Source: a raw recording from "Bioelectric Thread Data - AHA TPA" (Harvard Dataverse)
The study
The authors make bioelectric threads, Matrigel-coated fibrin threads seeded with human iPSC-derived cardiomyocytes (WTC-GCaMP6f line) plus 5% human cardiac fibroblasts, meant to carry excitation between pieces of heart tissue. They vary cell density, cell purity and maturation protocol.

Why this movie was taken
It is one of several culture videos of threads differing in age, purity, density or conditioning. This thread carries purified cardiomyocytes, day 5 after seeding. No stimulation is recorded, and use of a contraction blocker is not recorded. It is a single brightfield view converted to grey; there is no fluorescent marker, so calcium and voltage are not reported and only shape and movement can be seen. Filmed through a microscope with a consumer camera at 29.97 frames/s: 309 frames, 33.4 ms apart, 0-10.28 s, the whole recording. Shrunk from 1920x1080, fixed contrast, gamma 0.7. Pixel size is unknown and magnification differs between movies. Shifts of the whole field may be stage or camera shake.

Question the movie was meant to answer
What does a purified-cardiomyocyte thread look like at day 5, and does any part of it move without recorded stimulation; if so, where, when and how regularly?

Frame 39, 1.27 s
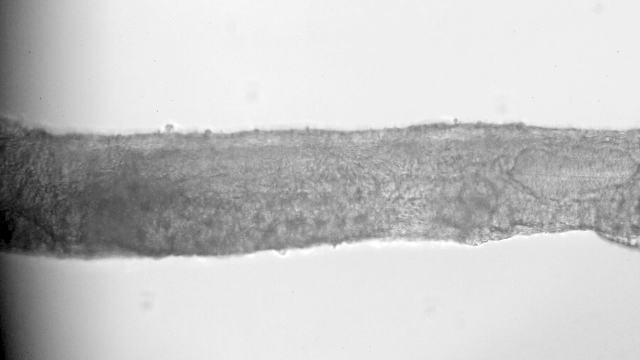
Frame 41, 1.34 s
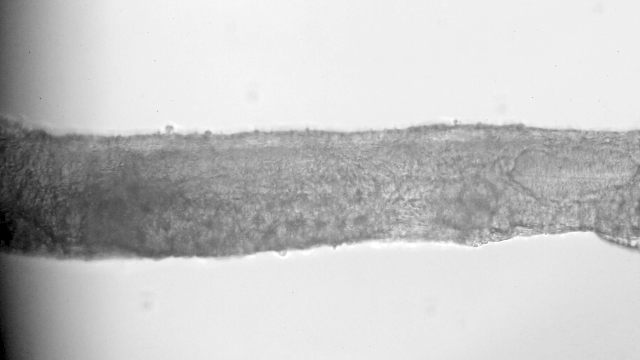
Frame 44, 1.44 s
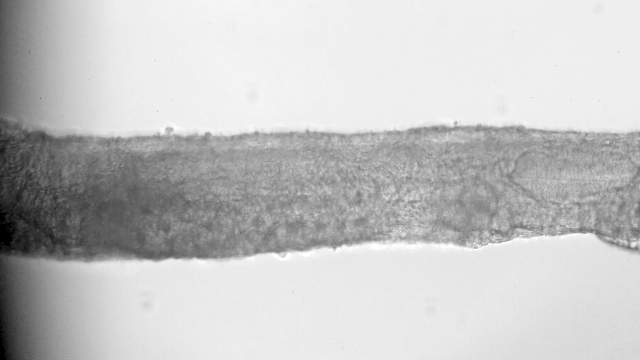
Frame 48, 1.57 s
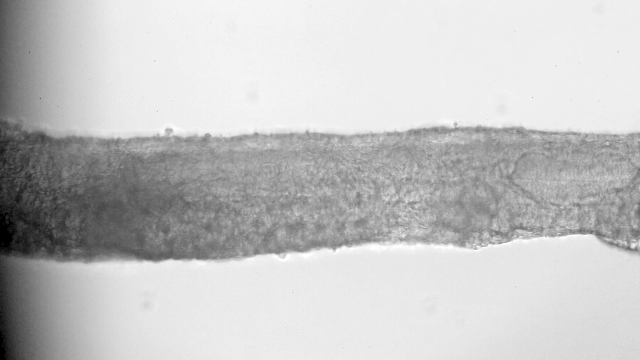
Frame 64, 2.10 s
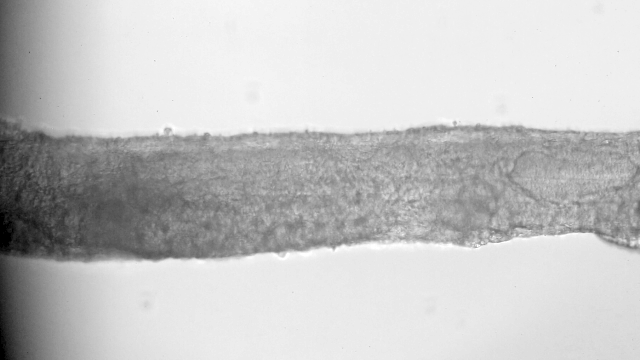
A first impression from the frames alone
The cord swings past its resting line to the opposite side in each beat. Seen: after lifting by about 3% of its width, the cord crosses rest near 1.34 s, goes about 2% beyond it by about 1.7 s and settles by about 2.5 s. The second beat does the same, peaking near 9.15 s. Established: viscous drag should dominate for a thin soft cord in medium, so passive recoil should not overshoot. Inference: a second pull may act in the opposite direction, from cells on another side of the core or another stretch activated later, or layers may relax unequally. A single event would then contain two mechanical strokes from tissue activated in sequence, which matters for a thread meant to conduct.

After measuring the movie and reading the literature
Heart-cell thread swings past rest after each beat
In both of its two filmed beats, a thread of human heart cells swings sideways one way and then past rest the other way; the pattern can be explained by one contraction and passive drag, but a second, unseen pull is not ruled out.

The decisive tests could not be run: the whole thread is not in view, there is no calcium signal, and no blocked thread was deflected and released. My search for a second shortening was weak, finding an injected full-size late twitch in only 22 of 54 windows. What follows favours a passive account without excluding a second pull.

The swing is real. In 2 of 2 beats, and in all 24 tracked blocks, the cord lifts 3-4 pixels, about 3% of its width, crosses rest, and goes 1.6-3.3 pixels beyond it before settling. Dust marks do not follow. They may lie on the optics, but beat-locked shortening and bending are not what a stage shift would give. This is one projection: changes in focus and outline width mean that some tilt or roll may be mixed in. Raw frames were tracked singly, so averaging did not create the swing.

Average shortening in view has one peak, near the moment when the cord crosses rest. The sideways position fits shortening minus its own low-passed copy, time constant 0.25 s, with nearly equal free coefficients, and beat 1 predicts beat 2. A springy, damped thread pushed by a force that follows the rate of shortening would behave so. The fit is not unique: two opposed delayed strokes do as well, 8 of 200 invented single-peaked drivers came close, and a critically damped oscillator driven by the rate also fits.

Some evidence leans against layers taking turns: the lower half always shortens more than the upper, yet curvature reverses with the swing. Other evidence leans the opposite way. Sideways motion starts slightly before visible shortening; 3 of 54 windows shorten late and 14 are stretched; and a small strain component, 3.2% of variance, follows the swing. So the driver may lie partly outside the view, and uneven or late activity remains possible.

The reader's premise that drag forbids overshoot is too strong: it holds for release of a single passive mode, not for drag driven in both phases (inference). An overshoot alone therefore does not show two activations.

The effect is not general. A day 3 thread shows it in 2 of 5 blocks; a day 1 thread lacks it sideways and its fit has the opposite sign; two fast-beating threads could not be scored.

The record is silent and no source paper was found. The nearest opened work, on cardiac fibrin microthreads, measures strain and conduction; the passages read do not mention a two-way swing. What is left as new is modest: one thread, two beats, cause untested.

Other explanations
A. Second active pull from later tissue, outside or inside the view: about 28%. For: two-stroke fit R2 0.978 on beat 1, 0.984 on beat 2; sideways motion starts early; 3 of 54 windows shorten late, 2 of 54 shorten more late than at the peak in both beats. Against: needs two roughly equal opposed strokes; the strongest strain component, 93.8%, is single-peaked.
B. Regions or layers that contract and relax unequally: about 12%. For: 14 of 54 windows are stretched while others shorten, some recoiling after 1.34 s; mid-right is stretched first and shortens slightly at 1.67 s; upper rows finish 0.1 s later. Against: whole-row difference keeps one sign.
C. Inertia: about 4%. Ringing driven by shortening fits poorly (R2 0.18 without lead; 0.66 with a 0.4 s lead). A critically damped oscillator driven by the rate of shortening fits at R2 0.98 (1 Hz, damping ratio 1.0, lead 0.1 s). That is rate driving without ringing, so some inertia is not excluded.
D. Roll or tilt seen in projection: about 5%. For: focus energy changes by -3 to +2%; outline width changes by up to about 1 px at one column. Against: both outlines move both ways. Depth is not measured.
E. Stage, camera or focus artefact: about 1%, see dust and shortening above.

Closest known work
Nearest opened: PMC6004416 (keyword passages), fibrin microthreads seeded with pluripotent stem cell-derived cardiomyocytes. Same: similar construct, video speckle tracking. Differs: reports beat rate, strain, contraction angle and conduction velocity; no sideways overshoot in the passages read. Left as new: the two-way sideways swing and its timing against shortening, in one thread.
PMC13492994 (keyword passages): strain, asynchrony and displacement modes, including lateral and rotational ones, in 670 anchored microbundles. Differs: anchored tissues, modes at peak contraction; no overshoot in the passages read.
PMC12423653 (not opened, abstract opening only): theory of active filaments whose shape follows internal forcing.
PMC10965069, PMC11304080 (not opened): microbundle tracking tools.

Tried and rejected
Rate of shortening alone: R2 0.63 on the centre trace. Axial displacement as driver: R2 0.92-0.94. Rotation as driver: poor and unstable. Earlier claim that nothing in view shortens a second time: withdrawn. It rested on one peak time per window; a rise test then flagged 38 of 102 overlapping windows during the down-swing in both beats, most of them stretched earlier, so recoil is likely but late activity is not excluded, and injected twitches showed low power. Earlier claim that inertia is rejected: narrowed. Texture width strain: biphasic but carries the jitter of sideways motion and disagrees with outline widths, not used. First dust boxes misplaced or too noisy, remeasured. A check failed and was redone as a check.

